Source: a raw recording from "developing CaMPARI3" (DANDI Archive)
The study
CaMPARI is a fluorescent calcium sensor that violet light converts permanently from green to red while calcium is high. Its fluorescence also dims reversibly when it binds calcium, the opposite sign to GCaMP. CaMPARI1 and candidate variants were expressed in mice with viral vectors and compared by two-photon imaging of visual cortex.

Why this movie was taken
It is one of many recordings for comparing variants, and may be uneventful. Living mouse phpV12-1 expresses CaMPARI1 variant 12 from a PHP.N-capsid virus injected retro-orbitally. Visual cortex, about 115 µm deep, 950 nm, during visual stimulation of unstored type and timing. Left: fluorescence (active neurons should darken). Right: same area, fall below each pixel's 85th percentile in this clip, in noise units, 1 (black) to 10 (white). Clip 0 to 59.6 s, 150 frames, 0.4 s apart, 12 raw frames averaged each, from mid-recording; smoothed in space and time; fixed contrast. A 172-pixel crop of a 512-pixel field, enlarged 2-fold; crop and excerpt were chosen using the authors' traces, not at random. Scale not recorded. Motion and bleaching uncorrected; flickering mottle is noise, and movement, bleaching, stray light or vessel shadows can also show on the right.

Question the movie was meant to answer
Does the sensor's fluorescence change during the recording, and if so where, when and for how long?

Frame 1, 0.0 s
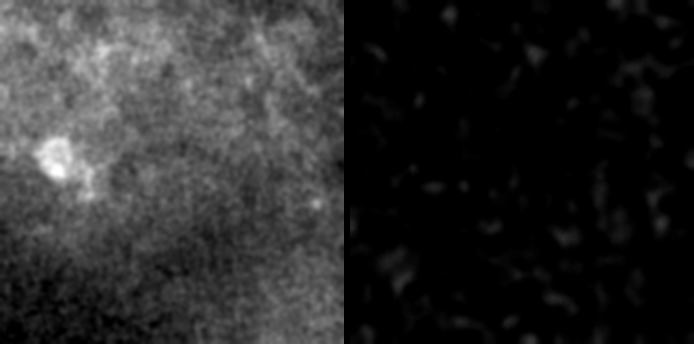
Neurons and their tangled processes in superficial visual cortex, probably near the layer 1 to layer 2/3 border at this depth, are mostly near their brightest for this clip, so the sensor reports no clear calcium rise yet. The fall map holds only faint, scattered mottle, with nothing matching a cell. Because bleaching is uncorrected, early frames could also look bright for that reason.

One cell body stands out, with a bright rim around a slightly dimmer centre. That fits a neuron holding CaMPARI in its cytoplasm and largely out of its nucleus, as CaMPARI's export signal is known to do. A short bright structure beside it may be a process or part of another cell. The hazy signal elsewhere is probably neuropil, the mesh of dendrites and axons, and the darker tissue below the cell may be sparse expression or a vessel's shadow.

When a neuron fires, voltage-gated channels admit calcium, which binds the sensor's calmodulin and dims it; pumps and buffers then clear the calcium and fluorescence recovers. The recording probes whether visual input drives such dimming with variant 12. A soma-shaped or process-shaped fall that later recovers would support activity, whereas field-wide or edge-shaped changes would suggest bleaching or movement.

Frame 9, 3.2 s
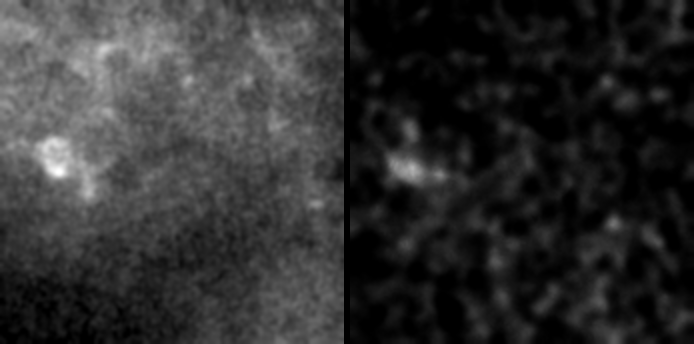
The bright neuron has begun to dim, which is what variant 12 should do if calcium is rising in its cytoplasm. The sensor shows almost no fall up to 2.0 s, a clear one by 2.8 s and a stronger one at 3.2 s. The fall is strongest over the lower part of the soma and reaches into the short structure beside it. If both belong to one neuron, a burst of spikes could have opened calcium channels in soma and process together.

The surrounding neuropil dims weakly and patchily over the same second. That could be many axons and dendrites becoming active together, perhaps visually driven, but the stimulus timing is unknown. A small shift in focus is a real alternative: the fall is uneven across the soma, a separate patch lies just above it, and the dark centre looks clearer. Bleaching alone would not start this abruptly. Recovery is not yet visible, so activity is plausible but unproven.

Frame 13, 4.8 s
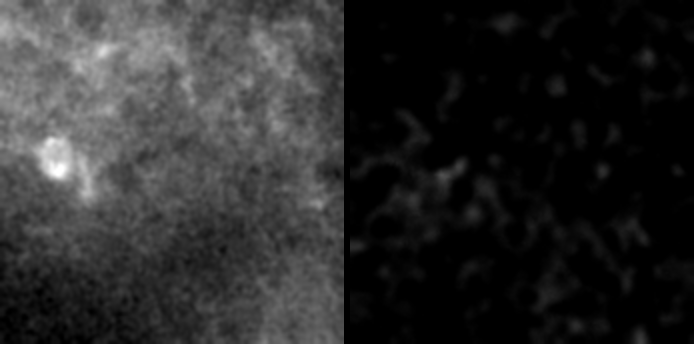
The neuron's sensor has regained about half of its lost brightness, so if the dimming was a calcium rise, calcium has been only partly cleared. The fall is deepest at 3.2 to 3.6 s, at about 16% of the soma's signal above its surroundings. It shrinks to a faint ring on the fall map by 4.0 s and to little by 4.4 s, yet the soma is still about 8% low at 4.8 s. Recovery excludes permanent bleaching as the main cause. It would suit a brief burst of spikes, after which pumps and exchangers extrude calcium and the sensor's calmodulin slowly releases it.

The neuropil's weak fall fades over the same second, consistent with shared activity ending. The cell moves sideways by only about 1% of its width, too little to dim the whole soma, but a small shift in depth remains a rival. The soma's dark centre fills in at 3.6 to 4.0 s and reopens by 4.8 s, and the adjacent structure looks longer. That structure stays about 20% low while the soma brightens, so the two do not recover together.

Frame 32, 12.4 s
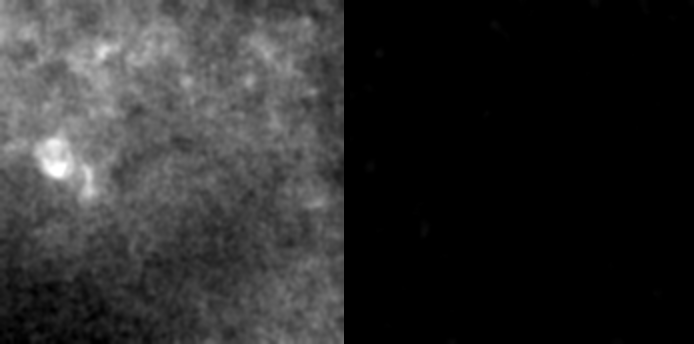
The neuron finishes its recovery slowly and shows no second soma-shaped fall through 12.4 s. Its soma stays about 6 to 9% low until roughly 8.5 s and returns to its brightest only between 9 and 11 s. Slow release of calcium from the sensor, or a low rate of continued firing, could leave such a tail; CaMPARI1 is known for slow calcium unbinding (PMC6202339). A slow change in focus could do the same. Full recovery means that bleaching has cost little so far.

The tissue around it shows only faint, shifting mottle until about 10 s. That mottle then nearly vanishes by 11.2 to 12.4 s, meaning the whole area is close to its brightest for the clip. Neuropil calcium settling to a low level could do this, but the change also spans the dim region with little sensor, so stray light, perhaps from the stimulus screen, or a small change in focus is at least as likely.

The soma's dark centre and the adjacent structure keep changing in clarity without a matching fall, so a clearer centre is weaker evidence for movement than I suggested.

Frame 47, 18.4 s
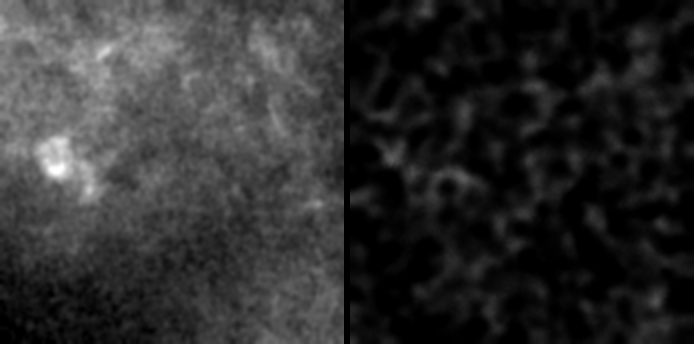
The bright neuron still gives no sign of a second large calcium rise. Variant 12 stays bright in its soma through 17.6 s, and at 18.4 s only the soma's outer upper edge shows a weak fall, well short of the earlier whole-cell dip. Calcium in the cytoplasm should dim the soma more evenly, so a slight shift of the cell's edge fits better.

The surrounding tissue dims weakly around 14.4 s, returns almost to its brightest by 16.4 s, then dims more widely by 18.4 s. Neuropil axons and dendrites active together could do this, but the dimming also spans the region with little sensor, so a shared change in focus or light is at least as likely.

A small area beside the short bright structure dims at 14.4 to 15.2 s and again from 17.6 s. It could be a process with repeated small calcium rises, but its outline keeps changing, which suggests movement or noise.

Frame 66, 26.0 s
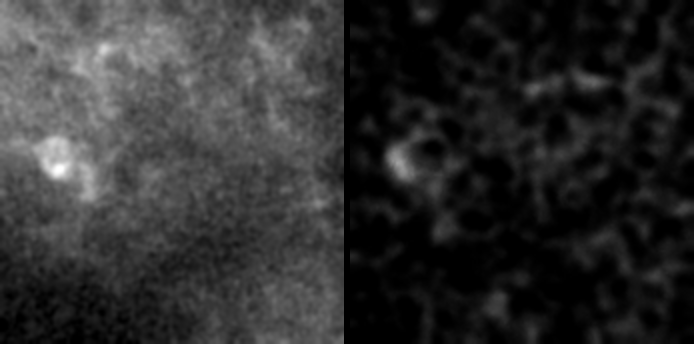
The bright neuron may be starting a second, clearer calcium rise. A weak dip of about 7% of its signal above the surroundings passes at 18.8 to 19.6 s, mainly on one side, and is mostly gone by 20.4 s. The lower soma then stays faintly low at 22.4 to 23.6 s, forms a small distinct spot at 24.8 s, and by 26.0 s a crescent covers one side while the whole soma is about 11% down. Calcium entering during spikes should spread through the thin cytoplasm around the nucleus, yet one side has dimmed by about 17% and the other by only 7%. The cell is displaced sideways by about 1% of its width, which could explain only part of that difference and almost none of the average fall. A calcium rise is therefore possible, and dimming around the whole soma with matched recovery would strengthen it.

The neuropil stays mostly quiet. One patch far from the neuron dims at 19.6 s and largely recovers by 20.8 s, and a thin elongated fall appears elsewhere at 26.0 s. Either could be a briefly active dendrite or axon, but a small depth shift is as likely.

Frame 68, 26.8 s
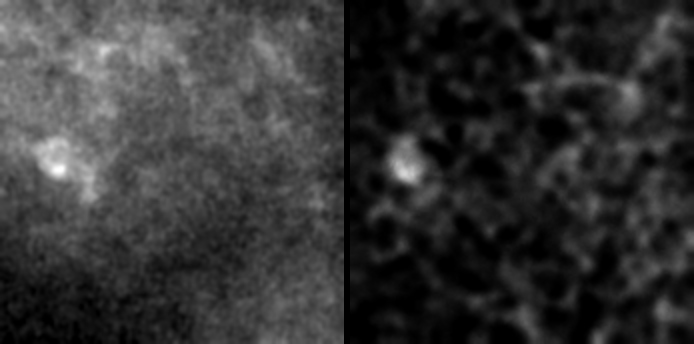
The bright neuron now gives better evidence of a second calcium rise. The sensor's fall is one-sided at 26.0 s, then fills most of the soma by 26.8 s. Calcium entering during spikes would be expected to dim the whole cytoplasm, and by now both sides and both halves have lost a similar share, about 15% of their signal above the surroundings. The lower half scores highest mainly because it is brightest. A depth shift is not excluded, because the fall began one-sided, and the adjacent structure dims mainly at its lower end. Recovery is not yet visible.

The thin fall in the neuropil persists and joins into a longer arc, with a branch-like extension at its far end. An active dendrite or axon could look like this, but so could a shifting vessel edge. Weak dimming also spreads through nearby tissue, which suggests either shared neuropil activity or a small change in focus.

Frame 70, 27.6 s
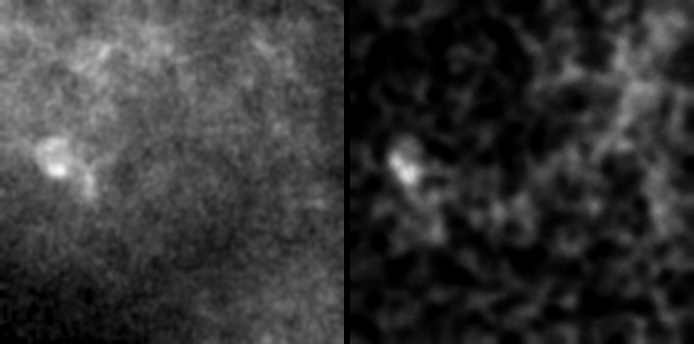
The bright neuron remains dimmed through its whole soma, so its second probable calcium rise holds near its deepest. The fall map looks uneven by 27.6 s, weaker in the upper half and strong along the lower edge, but the halves have lost similar shares of their signal, about 12 and 15%, and the two sides are alike. The brighter lower cytoplasm scores higher for the same fractional dimming. Near-uniform dimming is what diffusion within a small soma should give.

The adjacent structure looks longer and more clearly forked, so a small depth shift may accompany the episode. Sideways displacement has returned close to zero while the soma stays dim, so it cannot be the cause.

The neuropil's weak dimming spreads into a broad oblique band far from the neuron, while the earlier arc blurs into it. That change weakens the idea of a single active dendrite or axon. Many processes becoming active together could produce it, as could tissue shift or a vessel's changing shadow.

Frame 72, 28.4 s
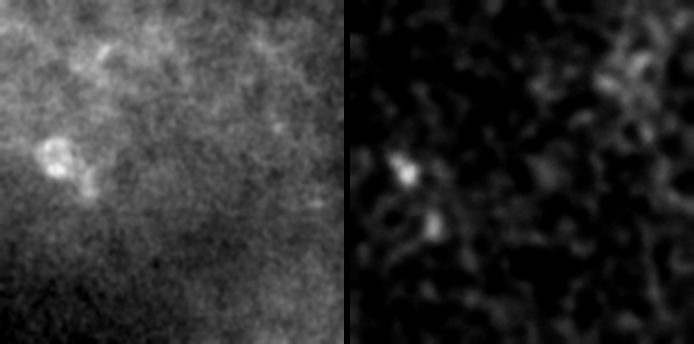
The neuron's soma is only beginning to recover, roughly 3 s after this second episode began, so calcium probably remains raised in part. By 28.4 s the upper half has regained about half of its lost brightness, while the lower half is still near its deepest, about 16% down. Free cytoplasmic calcium should not differ this much across a small soma, so the lag may reflect depth movement, an overlying bright structure or noise as well as clearance.

A second compact fall grows just beyond the lower end of the adjacent structure and peaks at 28.4 s. Sideways displacement is at most about half a percent of the soma's width, far too small to expose dimmer tissue along two edges. A depth shift or local calcium in a process below the soma could explain the compact fall, and the frames do not separate them.

The soma's dark centre reopens while the fall shrinks, so its clarity does not track recovery.

The broad neuropil dimming breaks up and fades, leaving a weak patch far from the neuron. Shared activity ending, or tissue returning toward its former depth, could explain this.

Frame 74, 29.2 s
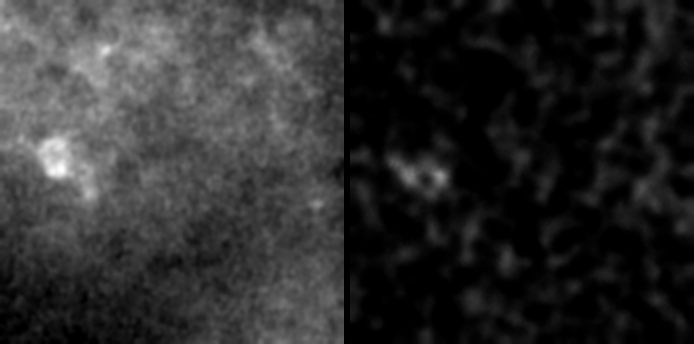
The neuron's soma is about half recovered from its second episode, and its recovery pauses. Its average deficit is 7 to 8% of the signal above the surroundings at 28.8 to 29.2 s. The upper half is nearly restored, while the remaining fall on the map thins to a strip along the lower edge. Calcium may be clearing slowly, or a little firing may persist.

The adjacent structure now dims in its upper part, starting at 28.8 s and reaching about a quarter of its signal by 29.2 s, just as the compact fall beyond its lower end fades to mottle. By 29.2 s the soma-edge strip and this new fall join around a small unaffected gap between the two objects. Spikes in one neuron should raise calcium in soma and process almost together, so this late dimming points to a separate cell or to a small depth shift. Sideways displacement of the cell is under 1% of its width and is too small to cause it.

The distant neuropil patch fades to background within the same second, so the weak dimming there was transient. Shared activity ending and tissue resettling remain indistinguishable.

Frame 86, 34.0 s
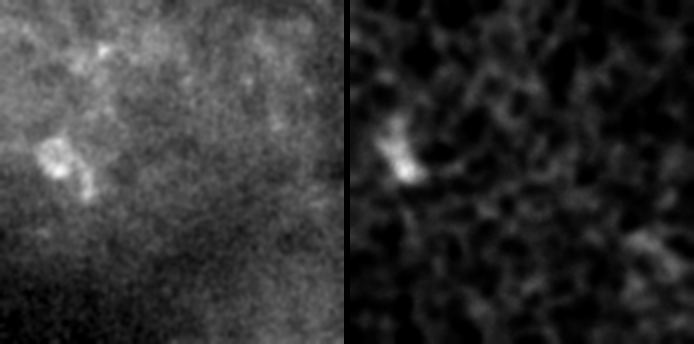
The bright neuron has probably begun a third calcium rise, the most convincing so far. The remains of the second episode fade by 30.8 s, and from 31.6 to 33.2 s variant 12 sits near its brightest across the tissue, so little has been lost to bleaching. By 34.0 s, within 0.8 s, the sensor dims over most of the soma, again most strongly in its lower part. That abrupt onset suits calcium entering during a burst of spikes.

The adjacent structure stays bright and keeps the shape it had before the soma dimmed, which weakens the case for movement. If it belonged to the same neuron it should probably dim too, so it may be part of another cell. The fall also extends just above the soma, as in the first episode, perhaps into a dendrite.

Weak dimming appears across the neuropil and the sensor-poor region together, so a shared change in focus or light still contributes, or neuropil activity does. Recovery is not yet visible.

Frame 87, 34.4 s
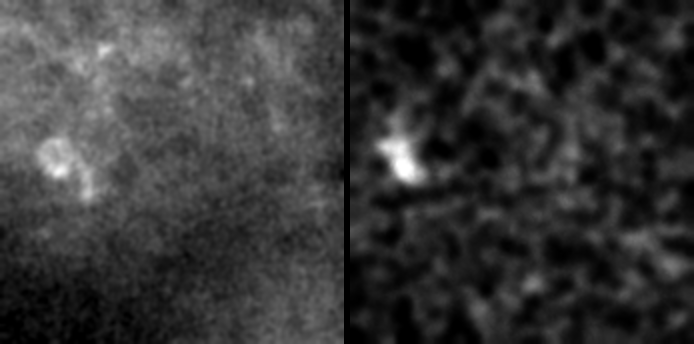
The bright neuron's third probable calcium rise is still building, with calcium entry apparently outpacing clearance. The soma's fall deepens from about 14 to 18% of its signal above the surroundings between 34.0 and 34.4 s, and the cell visibly dims. The lower half nears the top of the noise scale because it is brightest, but the upper half has lost the same share. More spikes could be adding calcium, although slow sensor binding and the temporal smoothing would also make one brief burst appear to build.

The cell is not measurably displaced sideways, and the adjacent structure stays in place and comparatively bright, so sideways movement explains this episode poorly. A depth shift is harder to exclude. The soma looks like a ring, but its rim-to-centre contrast varies as widely between episodes, so this says little about focus. The fall above the soma weakens slightly, giving little support to my idea of an active dendrite there.

Distant neuropil dims only slightly more, in patches close to the noise, so the strong response remains confined to this cell.

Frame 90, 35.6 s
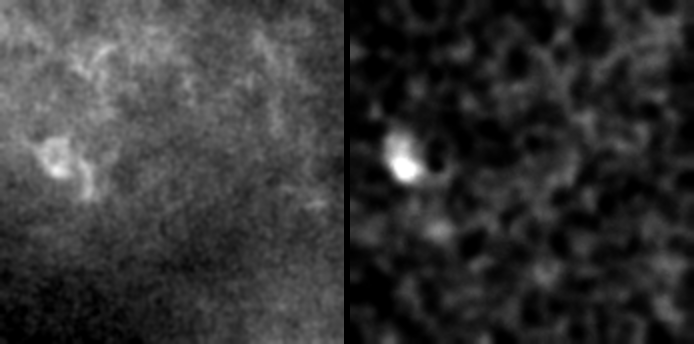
The neuron's soma reaches its deepest dimming at 35.2 s, about 22% of its signal above the surroundings, so calcium there probably peaks around then. By 35.6 s the upper half has begun to recover, at about 18% down, while the lower half stays near 24%; the extensions above and beside the soma have faded. That difference is modest, so most of the fall is shared across the cell, as diffusing cytoplasmic calcium should be.

A small movement may add to the pattern. The adjacent structure lengthens toward the soma and a branched process farther away sharpens, which fits a small change in depth. The soma's ring keeps its contrast, however, and the cell's sideways displacement is only about 1% of its width, enough to tilt one side against the other slightly but not to dim both.

The lower end of the adjacent structure starts to dim as the soma peaks, and a weak patch appears below it, as in the second episode. Either could be a process with a later calcium rise, or a depth shift. Distant neuropil shows only weak mottle, so no shared response is clear.

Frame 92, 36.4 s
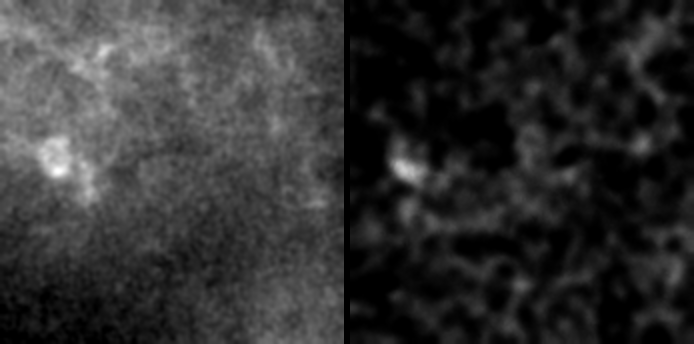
The neuron is now clearing its third probable calcium rise, with variant 12 regaining brightness as calcium leaves it. The soma's deficit shrinks from about 21% of its signal above the surroundings at 35.6 s to 18% at 36.0 s and 14% at 36.4 s. The upper half has regained about half of its loss, and the lower half rather less. A steep onset followed by this slower decline suits spike-driven entry, then pumping and slow release from the sensor, and bleaching would not reverse.

The lower soma lags by several tenths of a second even when its greater brightness is allowed for, so more sensor alone does not explain the delay. A lasting calcium difference within one soma is unlikely; a small depth shift, an overlapping bright structure or noise could contribute.

The adjacent structure loses sharpness and has itself dimmed by 10 to 20% by 36.4 s, roughly 1 s after the soma's trough. A separate cell active slightly later, or movement in depth, would fit better than one neuron's spikes reaching both together.

The patch below that structure fades into shifting mottle. The neuropil shows no clear shared response.

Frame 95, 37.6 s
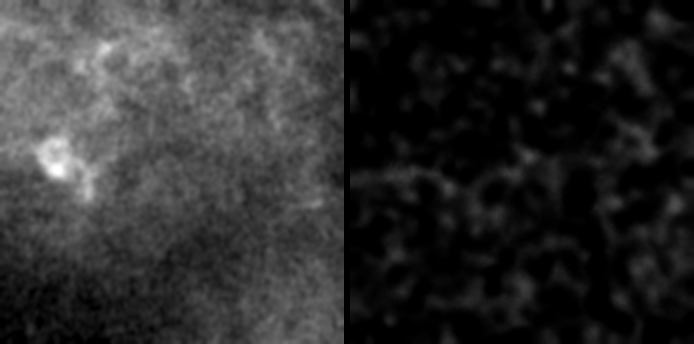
The neuron has nearly finished its third episode, so most of any calcium rise has been cleared from its cytoplasm. The sensor's fall in the lower soma weakens steadily, to about half by 36.8 s, a faint strip by 37.2 s and little above the mottle by 37.6 s, when the soma is only about 4% short of its brightest. The dimming is visible from 33.6 to about 37.2 s, or roughly 3.5 to 4 s, with a decline of about 2 s. It lasted about as long as the second episode but went about half as deep again. More spikes close together could deepen a response in this way, and pumping plus slow unbinding from the sensor would set the tail.

Much of the recovery happens by 36.8 s, while the soma and adjacent structure keep nearly the same shape, which favours calcium. The structure sharpens and seems to rejoin the soma only afterwards, so a small movement may still add to the last part.

The weak dimming in the neuropil and sensor-poor tissue fades too, so some shared change in focus, light or activity also ended.

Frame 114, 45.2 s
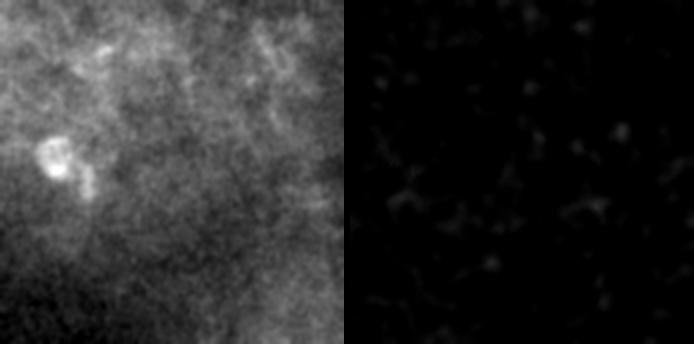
The neuron rests until about 41.6 s, then dims once more through its whole soma, a smaller candidate calcium rise. From 42.0 s the sensor falls to about 11% below its level relative to the surroundings at 42.8 s, half the depth of the third episode. It is still 9% down at 44.0 s and mostly recovered by 45.2 s, so the event lasts about 3 s. The fall map shows only a strip with a faint extension toward the adjacent structure, but the upper and lower halves lose nearly equal shares. One side leads and the other follows by about a second; a sideways displacement of about 1% of the soma's width could explain only part of that. A few spikes would admit this much calcium, and pumps would clear it. Confidence is moderate, because dips nearly this deep occasionally appear in soma-sized areas elsewhere.

The neuropil and the sensor-poor region dim weakly together at 42.8 s, again suggesting a shared change in focus or light, though neuropil activity could contribute. By 45.2 s nearly the whole area is close to its brightest, which means that bleaching has cost little.

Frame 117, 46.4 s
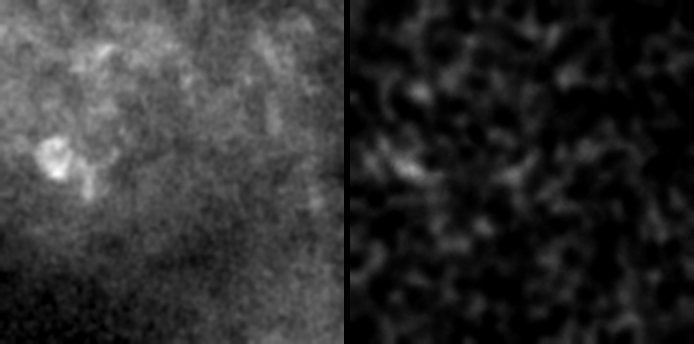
The neuron may be starting another small calcium rise. The soma is about 4% low relative to its surroundings at 45.6 s, 5% at 46.0 s and 8% by 46.4 s. The fall map shows a moderate diagonal strip through the lower part, but the upper and lower halves have lost similar shares, about 7 and 9%, so the dimming is more general than the map suggests. A few spikes could admit this little calcium. So far the fall is within the range that soma-sized areas elsewhere sometimes reach, and recovery is not yet visible.

Weak dimming spreads over the neuropil and the sensor-poor region in the same second, so a shared change in focus or light probably contributes. The adjacent structure also becomes thinner and more forked and dims by 10 to 15%, which suits a small depth shift. Two compact falls in the neuropil, one above the soma and one farther to its side, strengthen together with this wider dimming, so neither clearly marks an active process.

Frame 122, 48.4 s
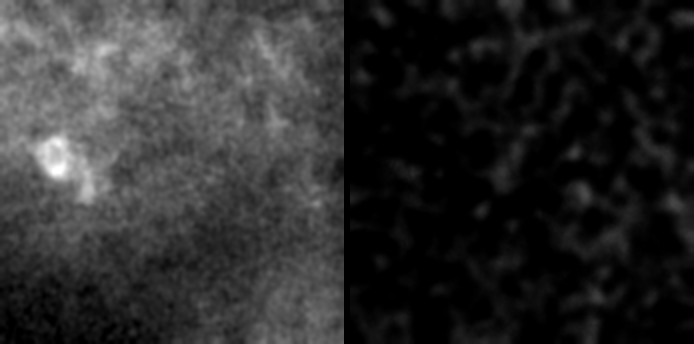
The neuron may have had another calcium rise, brief and already cleared, but this event is less even than the one at 42.8 s and no deeper. The soma as a whole is lowest at 46.8 s, about 10% down relative to its surroundings, and back by 48.0 s, so the episode lasts about 2 s. The lower soma makes a strong, compact fall, about 14% at 46.8 to 47.2 s. The upper half is only 6% down at 46.8 s, recovered by 47.2 s, and brighter than usual by 47.6 to 48.0 s while the lower half is still dim. A few spikes followed by pumping and sensor unbinding could give the brief average dip, but cytoplasmic calcium should not dim one half while the other brightens.

Movement therefore contributes strongly. The cell shifts by about 1% of its width in the matching direction, too little alone, so a change in depth or tilt is likely as well. The adjacent structure is thin and forked near the peak and broader by 48.0 s, while a weak fall below its lower end comes and goes.

Neuropil and sensor-poor tissue brighten together as the episode ends, so a shared change in focus or light may contribute.

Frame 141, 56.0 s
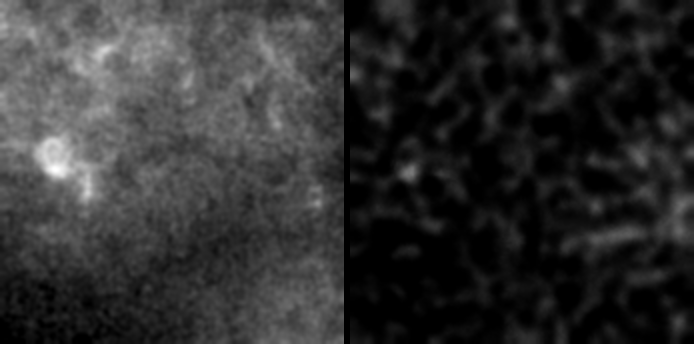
The neuron rests after the 46 to 48 s event, and the small fall seen at 56.0 s is better explained by movement than by calcium. Variant 12 is near its brightest in the soma from 49.6 to 52.0 s, so earlier dimming has fully reversed and bleaching remains slight. By 56.0 s a small moderate fall sits low in the soma, but the cell as a whole is only about 3% low relative to its surroundings. At 55.6 s one side brightens by about 5% while the opposite side dims by about 9%, and the cell sits nearly 2% of its width to one side, its largest sideways displacement so far. A cytoplasmic calcium rise would not brighten one side.

Neuropil and sensor-poor tissue were also at their brightest from 49.6 to 52.0 s, then dimmed weakly and most widely by 56.0 s. Such synchrony suggests shared light or focus rather than neuropil calcium alone.

A compact distant fall at 53.6 s is gone by 54.8 s, and an elongated one along the edge of the darker tissue appears at 56.0 s. Either could be an active process, but no matching structure dims clearly, and a shifting vessel shadow could explain the second.

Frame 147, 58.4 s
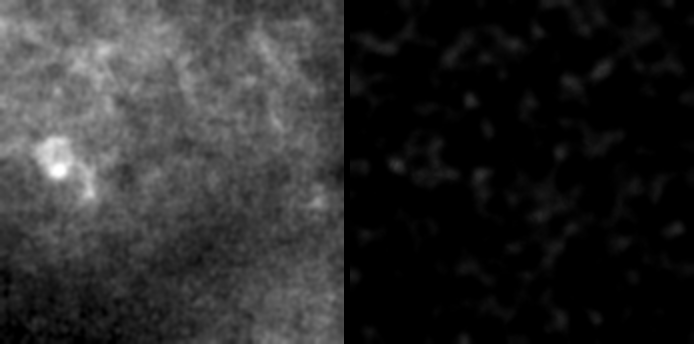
The neuron shows no new calcium rise. The compact fall in its lower soma loosens after 56.4 s into a faint one spread over the cell, which lingers to about 58.0 s and fades with the dimming of the tissue around it. Relative to those surroundings the soma is never more than about 3% low, and it slides back to its usual place by about 57.2 s. A faint strip along one edge of the soma at 57.6 to 58.0 s is too weak to suggest calcium.

The weak dimming of neuropil and sensor-poor tissue peaks at about 56.8 s, later than I had placed it, then fades over 1.5 s until nearly everything is bright by 58.4 s. Shared light or focus explains this more simply than calcium, though neuropil activity may contribute. It also shows that shared dimming of this size can occur without a large extra fall in the soma. The elongated fall breaks into shifting patches by 56.8 s, so an active process there is unlikely.

Variant 12's brightness this late shows that bleaching stayed slight. The third episode, from 34.0 s, remains the best evidence for a calcium response, confined to this one neuron.

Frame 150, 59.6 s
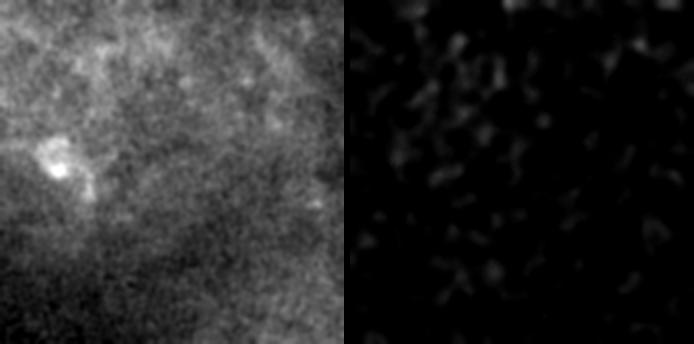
The neuron ends the clip at rest, with no clear new calcium rise. Variant 12 stays near its brightest in the lower soma through 59.6 s, and only a faint fall lies along one side of the cell, well short of the third episode. A small weak fall beside the top of the adjacent structure persists from 58.8 s while its outline changes slightly, so a slight shift or noise is more likely than a local calcium signal.

Weak, broken dimming grows through the neuropil above and beside the soma by 59.6 s. A few axons and dendrites could be becoming active, but the falls match no clear process, and the last frame is grainier, probably because smoothing has no later frames to draw on.

Overall, the sensor's brightness repeatedly fell and recovered in one neuron, and these seconds-long falls suit calcium entry and clearance. Sideways movement was too small to produce the deeper ones, but a change in depth is not excluded, and without stimulus times none can be tied to vision.

